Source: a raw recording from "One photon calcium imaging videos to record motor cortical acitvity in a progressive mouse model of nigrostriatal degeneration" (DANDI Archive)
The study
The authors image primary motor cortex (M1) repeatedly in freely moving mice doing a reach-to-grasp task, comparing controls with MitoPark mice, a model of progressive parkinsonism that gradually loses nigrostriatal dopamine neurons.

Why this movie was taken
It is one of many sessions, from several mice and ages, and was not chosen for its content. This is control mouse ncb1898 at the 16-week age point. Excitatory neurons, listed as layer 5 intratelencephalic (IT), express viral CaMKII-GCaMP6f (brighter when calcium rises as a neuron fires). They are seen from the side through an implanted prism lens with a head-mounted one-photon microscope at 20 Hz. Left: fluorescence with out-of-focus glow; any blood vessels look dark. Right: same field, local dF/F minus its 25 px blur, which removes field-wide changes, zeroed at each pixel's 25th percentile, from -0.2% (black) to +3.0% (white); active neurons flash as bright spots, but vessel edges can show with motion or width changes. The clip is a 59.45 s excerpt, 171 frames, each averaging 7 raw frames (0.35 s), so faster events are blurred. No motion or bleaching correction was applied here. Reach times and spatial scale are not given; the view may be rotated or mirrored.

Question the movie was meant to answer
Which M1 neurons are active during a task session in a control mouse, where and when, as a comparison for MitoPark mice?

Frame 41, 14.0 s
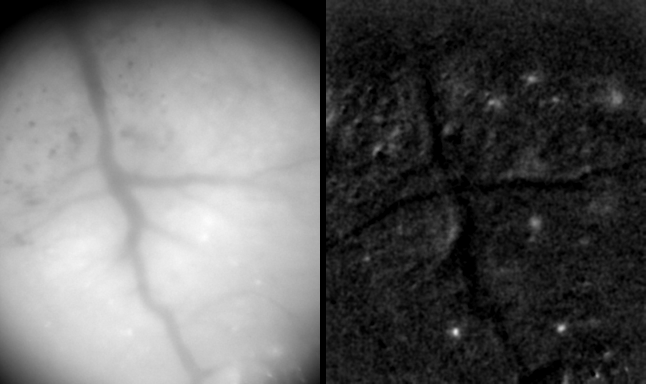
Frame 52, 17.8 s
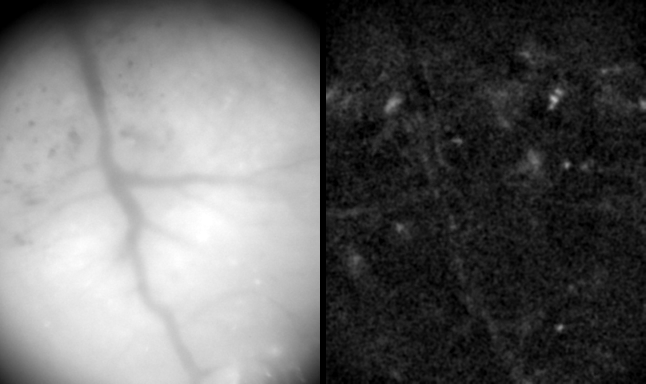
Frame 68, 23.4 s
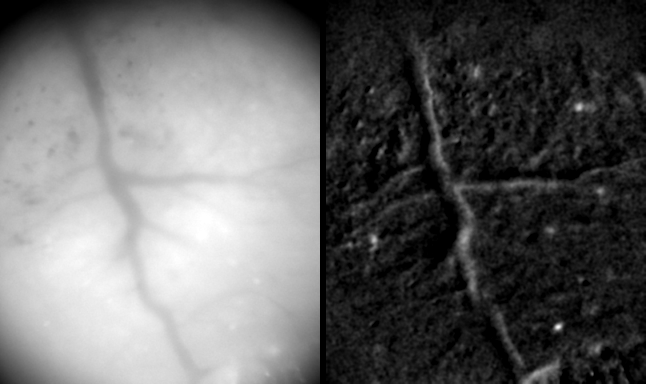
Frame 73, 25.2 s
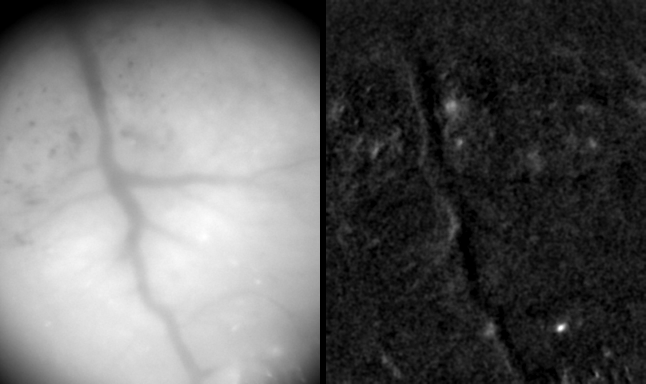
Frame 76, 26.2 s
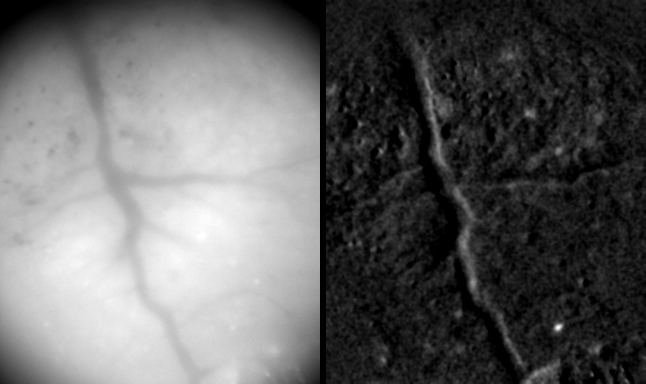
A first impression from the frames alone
The same three separated neurons are active together near 13 s and again near 47 s. Seen: at 13.3 s (frame 39) all three cells are bright, and at 47.2 to 47.6 s (frames 136-137) bright cells occupy the same three positions to within about the size of the tissue shift. The notes treat these as separate events and link the midway cell only across 41.3 and 46.9 s. Membership is partial: the midway cell fires without the other two at 41.3 s, the cell just below the branch reappears without the midway cell near 57.7 s, and the high cell stands out only in these two epochs on the sheets. Inference: a small distributed ensemble may have been reactivated about 34 s later, for example by a repeated movement or state. With many sources and some picked after the fact, chance overlap remains possible.

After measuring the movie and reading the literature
One scattered group of neurons fires together twice
In one minute of recording from a healthy mouse's motor cortex, 3 widely spaced cells, and 2 to 4 others out of 87 active spots, lit up together twice about 34 seconds apart; tissue movement does not explain it, chance is unlikely but not ruled out, and what the mouse was doing is unknown.

The first reader saw three separated cells bright together near 13 s and again near 47 s in the motor cortex of a control mouse. All three are there both times. After correcting sub-pixel tissue movement each sits in the same place to within about 2 px, and each trace rises to 7-31 times its noise and decays over seconds, as calcium does. Places 15 px away stay near baseline, frames with the same tissue shift outside the epochs are silent, and whole-field brightness is flat.

Could the processing have made it? Blur subtraction and a per-pixel baseline act on the whole field, and traces rebuilt from the left panel agree in both epochs. Averaging seven frames hides order within 0.35 s. The excerpt matters more: in one minute, two occurrences are all that can be counted.

Is it more than coincidence? As a triplet, no evidence: all 100 shifted data sets contained recurring triplets, typically 12. The whole field says more. Of 87 sources, 10 start an event in frames 35-41, 13 in frames 133-139 and 7 in both, where 1.5 are expected; the best such overlap has p=0.002 against shifted traces. The two epochs are also the most alike of all well separated moments (r=0.62, p=0.013), and there are 49 recurring triplets against at most 28 in shifted data. The counter-evidence is real. Without the reader's three cells, p runs from 0.007 to 0.25 by setting and the population test fails (p=0.21). Without two members that look different between epochs, p is 0.017, 0.133, 0.023 and 0.09 at four thresholds. One of five other movies passes the main overlap test, and none the triplet or population tests. I put non-chance at about 70%.

What is seen is a scattered set, 5 secure and perhaps 7 cells, active together twice in one clip of one mouse. Its three seed cells also fire apart, and no order is kept. What is untested is why: no reach times or video exist here, and the same cells could not be found at 18 weeks. A repeated movement or state is the simplest inference; replay is not supported.

The passages I read of the source paper report pair synchrony and grasp-aligned clusters, not recurrence of a set. Scattered recurring coactivity is already known in macaque motor cortex (PMC12192352), so this is another instance. These are CaMKII cells; IT identity needs the missing red channel.

Next: run the full session, count recurrences against shifted traces, and align them to scored reaches.

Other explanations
1. Chance plus picking after the fact, about 25%. For: each of 100 shifted data sets held recurring triplets, so p=0.005 for the chosen three is not selection-corrected; the tests without seeds or doubtful members are mixed. Against: the clip-wide tests with all cells.
2. Motion or vessel artefact, about 2%. Against: shift-matched frames are silent, shifts are below 1 px, footprints are compact, both panels agree.
3. Field-wide brightness or glow, or processing, about 2%. Against: whole-field brightness is flat in the epochs (z -1.4 to 0.5; correlation with the seven -0.18 to 0.10) and quiet neighbours show nothing.
4. One neuron's branches, or a shared out-of-focus source, under 5%. Against: 40-306 px apart, differing amplitudes and separate events in the three seeds. Not excluded for the closest pairs.
5. A general rise in activity, about 5%. Against: the active fraction is 0.073 and 0.108 in the epochs, clip mean 0.075, and the time-shuffle null keeps the population rate. Slow state changes shared by cells are not excluded.
6. Internal reactivation without repeated behaviour, about 10%. Untested; no order is preserved.

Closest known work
Nearest: PMC12192352 (opened, passages), macaque M1 and SMA, one-photon GCaMP6f: coactive pairs regardless of distance, and sequences recurring at least four times in 10 min, spread over the field. Same: scattered, recurring coactivity in deep motor cortex. Differs: species, ordered sequences, more repeats, known task. What is left as new is only an instance: an unordered set of 5-7 cells, twice, in one freely moving mouse.
PMC10601372 (opened, passages): mouse M1 layer 5a IT, a subset of neurons with high trial-to-trial correlation in a lever pull; head-fixed, trial aligned.
PMC9620742 (opened, passages): mouse layer 5B, movement-specific cells few and unclustered; cued push/pull.
PMC8376248 (opened, passages): recurring ensembles in visual cortex, with circular-shift surrogates; other area and layer, over weeks.
PMC13252005 (source, opened, passages): pair synchrony and grasp clusters only.

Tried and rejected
Motion as cause: rejected by shift-matched frames. Field brightness: flat. Fixed firing order: not found. Same cells at 18 weeks: source matching at chance. The triplet alone as evidence: rejected, because shifted data always contain recurring triplets. Sets without the seeds or without the two doubtful members: mixed. The first registration script failed on a library option and was rerun; a first robustness run returned nothing and was repeated in reduced form. A check's overlap tests used 150 shifts, so p cannot fall below 0.007. Thresholds and windows were tried in several combinations and the p values are not corrected for that.

